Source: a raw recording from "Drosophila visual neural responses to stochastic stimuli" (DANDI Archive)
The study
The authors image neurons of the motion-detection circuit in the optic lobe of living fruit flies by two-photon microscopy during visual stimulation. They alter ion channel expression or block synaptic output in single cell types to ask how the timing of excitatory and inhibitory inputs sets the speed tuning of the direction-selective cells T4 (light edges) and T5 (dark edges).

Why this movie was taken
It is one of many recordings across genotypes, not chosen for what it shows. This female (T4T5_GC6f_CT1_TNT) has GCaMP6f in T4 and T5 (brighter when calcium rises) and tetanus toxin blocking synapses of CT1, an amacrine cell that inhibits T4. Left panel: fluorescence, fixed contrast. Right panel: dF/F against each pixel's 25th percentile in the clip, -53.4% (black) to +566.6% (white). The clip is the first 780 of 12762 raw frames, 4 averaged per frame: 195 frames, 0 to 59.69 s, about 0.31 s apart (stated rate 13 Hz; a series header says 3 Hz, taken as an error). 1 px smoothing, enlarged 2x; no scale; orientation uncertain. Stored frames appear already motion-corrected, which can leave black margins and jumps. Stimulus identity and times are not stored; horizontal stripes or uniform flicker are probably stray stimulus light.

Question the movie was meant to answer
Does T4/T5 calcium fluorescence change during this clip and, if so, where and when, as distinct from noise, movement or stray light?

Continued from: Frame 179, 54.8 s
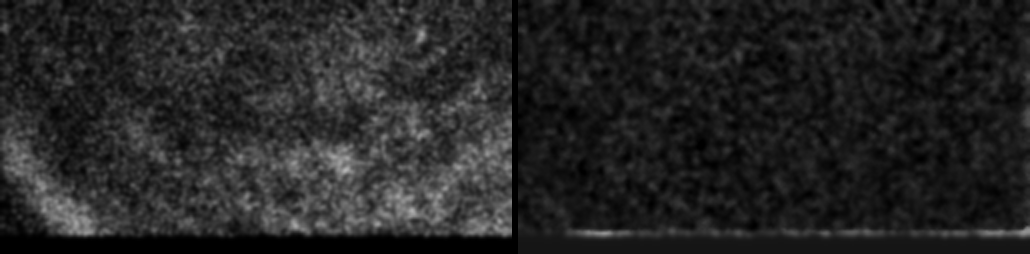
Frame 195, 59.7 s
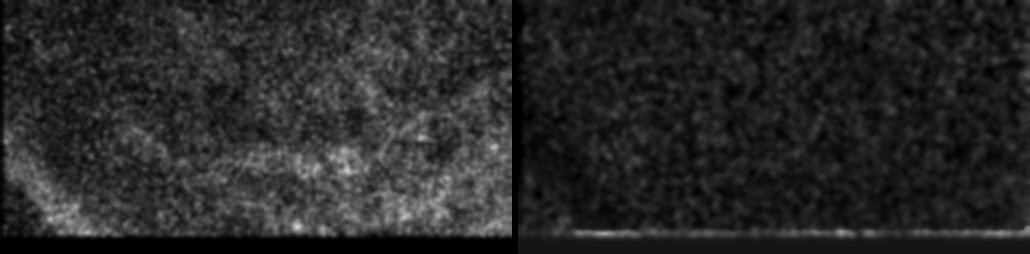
T4 and T5 end the clip at rest, with no calcium response in the curved band, the broad neuropil or the oblique strip. That strip is still faintly outlined at 59.7 s, so its neurites are probably still sampled but silent. The small spot in the far neuropil drops out near 58.2 s and comes back at 58.5 and 59.1 s without a dF/F rise, as expected of a neurite moving in and out of the plane. At 59.7 s the band, still displaced outward, looks narrower and dimmer, which position or depth explains better than calcium. From about 58 s the even background light starts a third rise, so another bright edge may be entering, but the clip ends before it is far advanced.

Over the minute, the strong response was the travelling one in strip and band from about 11 to 12.6 s, with a weak patch beside it, during the first rise in light. One small far patch brightened at 36.0 to 36.3 s, during the second. Both falls in light passed without a visible response. CT1 block alone produced no obvious sustained activity, but without exact stimulus records or a matched control its effect on speed tuning or response size cannot be judged.

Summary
T4 and T5 compare excitation and inhibition arriving from neighbouring points in visual space. Motion in a cell's preferred direction depolarizes it, calcium channels open, and GCaMP6f brightens. Here tetanus toxin should silence CT1, one source of that inhibition.

From 0 to about 10.5 s the neurites were near rest. Thin dF/F lines at 2.8, 4.6 and 5.5 to 7.4 s came and went with tissue displacement. At 11.1 s an oblique strip of neurites responded strongly, after a weak onset at 10.8 s. By 11.4 s activity had spread along the strip and recruited the curved band, with a weaker patch of neuropil beyond the strip's starting end. At 11.7 s the strip's first half was recovering while its far half and the band were active. The strip neared baseline by 12.6 s and the band about half a second later. This sequence probably reflects an edge crossing neighbouring receptive fields. Afterwards only a small patch in the far neuropil brightened, at 36.0 to 36.3 s.

A faint, even background glow rose from about 10 to 13 s, fell from 22 to 25 s, rose from 34.5 to 37 s, fell from 46.5 to 49.5 s and began rising near 58 s. It is probably stray stimulus light, and it suggests that bright and dark edges or fields alternated during the quiet periods.

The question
Yes: T4 and/or T5 calcium fluorescence changes once, strongly, in the oblique strip and curved band. Frames from 11.1 to 12.6 s show it, best at 11.4 and 11.7 s. The rise reaches about +450 to +550%, far above noise, follows anatomy, travels and decays in place, while the far neuropil stays at baseline and hardly moves. The weaker patch at 11.4 to 11.7 s, about +120%, is probably part of the same event. The patch at 36.0 to 36.3 s, about +75%, is a probable but less secure second response. The even glow is distinct from calcium: dark gaps gain as much as dense neurites, and other flies show similar rises and falls at about the same times. Other changes are faint, brief or tied to displacement, so weak responses could be missed.

The movie answers whether, where and when clearly at the level of structures. The main response during a rise in light favours T4, but the movie does not prove T4 versus T5, the layer or the exact stimulus, nor show what CT1 block changed.

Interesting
1. The visible start of the strip leads the visible start of the band by about 0.3 s, but the band is cut off by the image edge and brightens in step with the strip's far half. Both progress in the same direction and a thin process between them brightens. They may be dendrites and terminals of the same T4 cells. The order is secure; the identity is a guess. A wider field, T4-only GCaMP6f and edges of known position would test it.

2. The first rise in light drove the strip and band, while the second drove only a small far patch and neither fall drove anything visible. In an unmanipulated-driver fly, activity swept in opposite directions during the two rises, so direction selectivity could explain the strip. It explains the band less well, because that fly's band answered both. The edge may have missed these receptive fields, or responses may vary or depend on CT1. The timing is fairly secure; the cause is open. Repeated edges in four directions with logged times would test it.

3. The strip's first quarter falls from about +450 to +50% within 0.9 s, and no sustained activity follows. Other inhibition, or loss of excitation, may suffice without CT1 output. The fast fall is fairly secure because the surrounding tissue hardly moved. Inactive-toxin controls and GABA receptor block would test this.

